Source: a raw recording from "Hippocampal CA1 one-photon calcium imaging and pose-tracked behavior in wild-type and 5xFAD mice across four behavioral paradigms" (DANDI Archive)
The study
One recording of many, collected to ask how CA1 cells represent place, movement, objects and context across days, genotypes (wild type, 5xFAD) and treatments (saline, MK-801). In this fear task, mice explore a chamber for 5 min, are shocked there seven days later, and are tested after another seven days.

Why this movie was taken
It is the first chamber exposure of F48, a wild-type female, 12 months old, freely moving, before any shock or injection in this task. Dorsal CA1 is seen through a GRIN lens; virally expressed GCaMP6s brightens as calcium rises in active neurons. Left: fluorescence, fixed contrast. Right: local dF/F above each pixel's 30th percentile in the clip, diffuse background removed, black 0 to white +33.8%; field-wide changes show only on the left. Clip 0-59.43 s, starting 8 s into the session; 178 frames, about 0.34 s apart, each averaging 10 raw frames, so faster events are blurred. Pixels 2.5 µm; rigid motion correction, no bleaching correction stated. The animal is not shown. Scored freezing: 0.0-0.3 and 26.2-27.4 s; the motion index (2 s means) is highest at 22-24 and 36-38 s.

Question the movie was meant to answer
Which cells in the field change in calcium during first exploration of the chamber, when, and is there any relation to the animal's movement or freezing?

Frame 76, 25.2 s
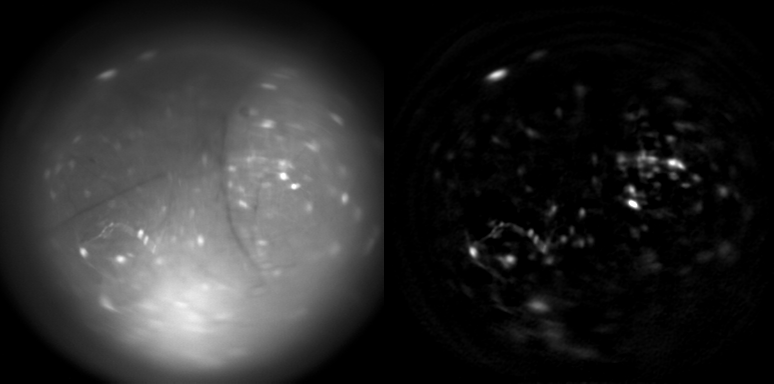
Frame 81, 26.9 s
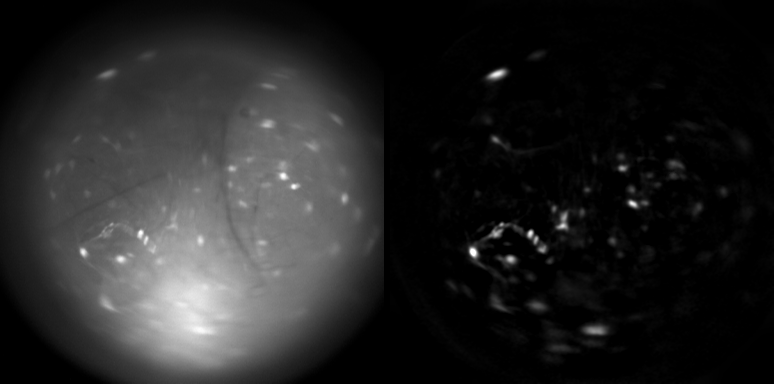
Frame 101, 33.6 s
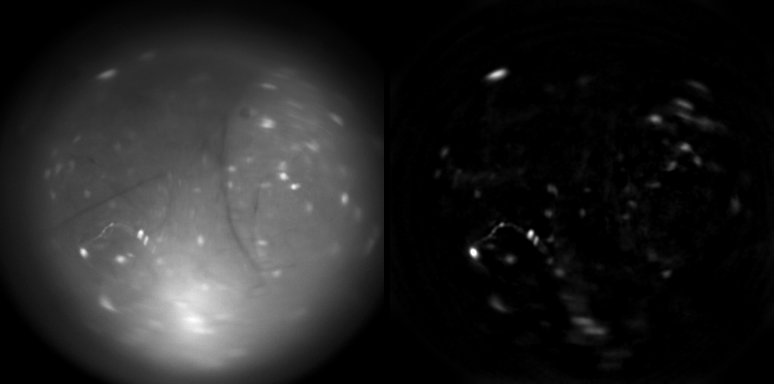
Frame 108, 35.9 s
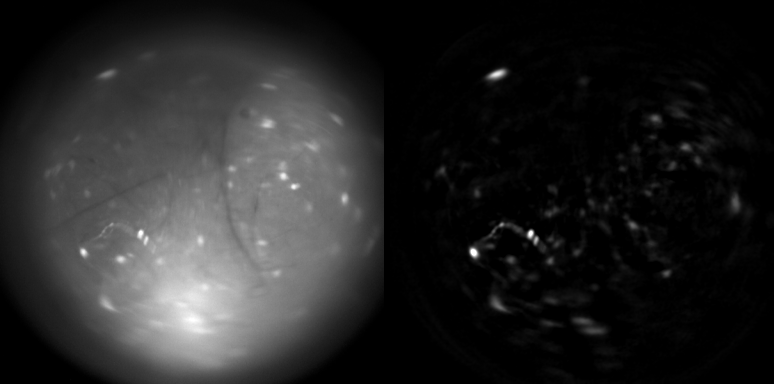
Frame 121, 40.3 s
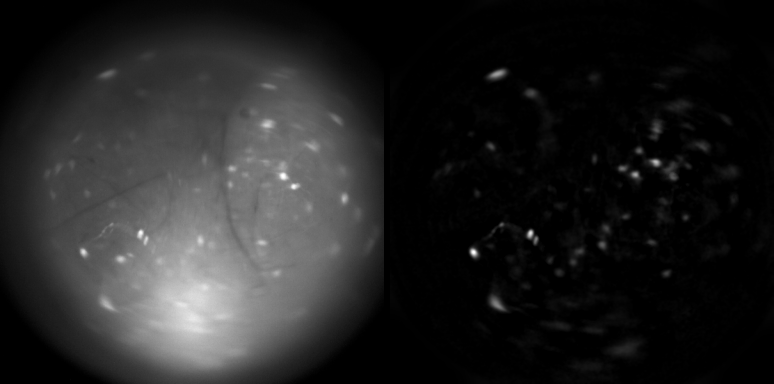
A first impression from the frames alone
Soma, beaded arc and two distant bodies behave like one slowly active unit for over 20 s. Seen: from about 24 s the soma, a continuous arc and a pair of compact bodies at the arc's far end rise together, stay bright together to about 38 s, decline together to 48 s as the arc breaks into beads, and reappear together at 49.4 s. The pair is already bright at rest before this, so it is not created by the event. The notes treat it as neighbouring cells rising in step. Inference: alternatives are one neuron whose long beaded process crosses two unrelated bright cells; a cell with thick in-plane swellings; or two or three coupled or commonly driven interneurons. Established: many hippocampal interneurons have smooth or beaded dendrites and some are coupled by gap junctions, while beading can also mark stressed dendrites. Sustained co-variation between separated bodies joined by a visible process is unusual in one-photon CA1 data and was not resolved by the notes.

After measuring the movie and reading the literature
Distant bright bodies flicker together along one arc
In one minute of one mouse's recording, a bright brain cell and a bright two-part body 150 µm away, apparently joined by a thin glowing arc, brightened and flickered nearly in step; whether they are one cell or several could not be tested.

Whether this is one cell or several was not tested: that needs a two-photon stack, cell markers or the whole session at native rate. The one re-test available, the same mouse a month later, failed because the pair was not visible. The claim is therefore one unit in one 59-s clip, with 0 repeats in 5 other movies.

What is seen is solid. A bright body sends a beaded, arc-shaped process 179 µm long to a compact pair. From about 22 s, near the largest burst of movement, soma and pair roughly triple above local background, stay high until about 38 s, then fade. In 4 of 4 separately detrended stretches they agree at r = 0.88-0.93, and their brightness ratio stays within 0.91-1.04. After correction for pixel noise they agree as well frame by frame as the two halves of the pair do. Background around the pair lacks the signal, and removing four neighbours and field brightness leaves r = 0.85.

Other measurements pull against a single unit. The pair reaches half-rise 0.5-0.7 s before the soma and fades later. Its two halves share signal beyond the soma. In the open field a pair signal of 33-43 units was expected and almost none found, though focus probably differs. Correlation alone is also not special: soma and pair A rank first of 10,899 distant pairs only in the high-passed measure and fourth in two others, and unlinked regions reach similar values.

Details of the first account change. The beads are there from the start and simply dim. Near the soma the arc is barely above background when fading. The return at 49.4 s is small. The two bodies may be one, perhaps crossed by a vessel. A fourth body follows loosely here and brightens alone in the open field, so it is probably another cell.

The likeliest reading, about 45%, is one horizontally lying interneuron-like cell; several driven or coupled cells remain close behind at 35%. Glia are possible because the promoter is not neuron-specific. The movement link is shared with other regions and its cause is untested. Ten-frame averaging, depth projection and the short excerpt could each exaggerate unity; projection over unrelated bodies is not excluded.

The record does not mention it and no dataset paper was found. The nearest work opened, PMC6428725, already shows soma and dendrites of horizontal CA1 interneurons rising together in locomotion. New here is only the far, soma-sized body that follows.

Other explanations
Two or three separate cells, commonly driven or coupled, with meeting or overlapping processes: about 35%. For: pair's earlier rise and slower decay, soma size, absence in the open field, A-B partial r 0.72; the lower body on the second process steps up alone there (r 0.27 with soma). Against: steady ratio, agreement as tight as within the pair. Nothing here tests gap junctions.
Glia or perivascular cells: about 10%. For: CAG is not neuron-specific (established), slow movement-linked event, possible vessel at the pair. Against: a 179 µm beaded process, neuron-like bodies, shared fast fluctuations.
Process overlying unrelated cells, chance: about 5%. For: unlinked distant pairs reach high-passed r 0.97 in F28 and 0.92 here. Against: those plotted rest on one or two transients; here 4 of 4 windows agree.
Optical artefact or common axial brain movement: about 5%. For: soma shares r 0.47 high-passed with the falling dominant cell (0.59 split-half), so some common signal exists. Against: 0.85 remains after removing neighbours and field brightness. Axial motion itself cannot be measured.
Newly beading stressed dendrite: not supported.

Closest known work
Nearest opened: PMC6428725 (passages read): two-photon imaging of horizontally oriented CA1 oriens/alveus interneurons in awake mice (9-10 cells); soma and dendrite calcium rise together in locomotion, up to 100 µm; typical dendrites about 200 µm. Same: soma and process rise together. Differs: head-fixed, two-photon, no second soma-sized body. Left as new: only that far body, 150 µm away, following the soma in a freely moving one-photon recording, in one case.
PMC10808551 (passages read): most CA1 PV and SOM interneurons increase with running speed and often lack discrete transients. Differs: no process-linked bodies in passages read.
PMC4179514 (review, passages read): calretinin interneurons have dendro-dendritic contacts and presumed gap junctions. Differs: anatomy, no in vivo calcium.
PMC4882376 (abstract only): coupled cerebellar Golgi cells correlated in vivo. Differs: region, method, timescale.
PMC12405281 (passages read): one-photon CA1 imaging in 5xFAD fear conditioning; no such structure in passages read.

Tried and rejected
New bead formation: rejected. Arc scatter, field brightness, clipping: rejected as sole cause. Strict zero lag: rejected for the rise, where the pair leads at half-rise, so my first 'no lag' statement was too strong. Rank 1 of 10,899 holds for the high-passed measure only. Thin-before-thick kinetics: not consistent. Vessel between A and B: suggestive only, since the ridge cannot be told from the dip between two bright bodies. Re-test in the same mouse: pair not visible. First script failed.
Processing: I measured the left panel, so the 30th-percentile display is not the source. Averaging 10 frames blurs fast differences and could inflate agreement. One-photon projection could lay a process over unrelated bodies at another depth; this is not excluded. The 59-s excerpt of a 5-min session holds one large event, so later independent firing of the pair could be missed.

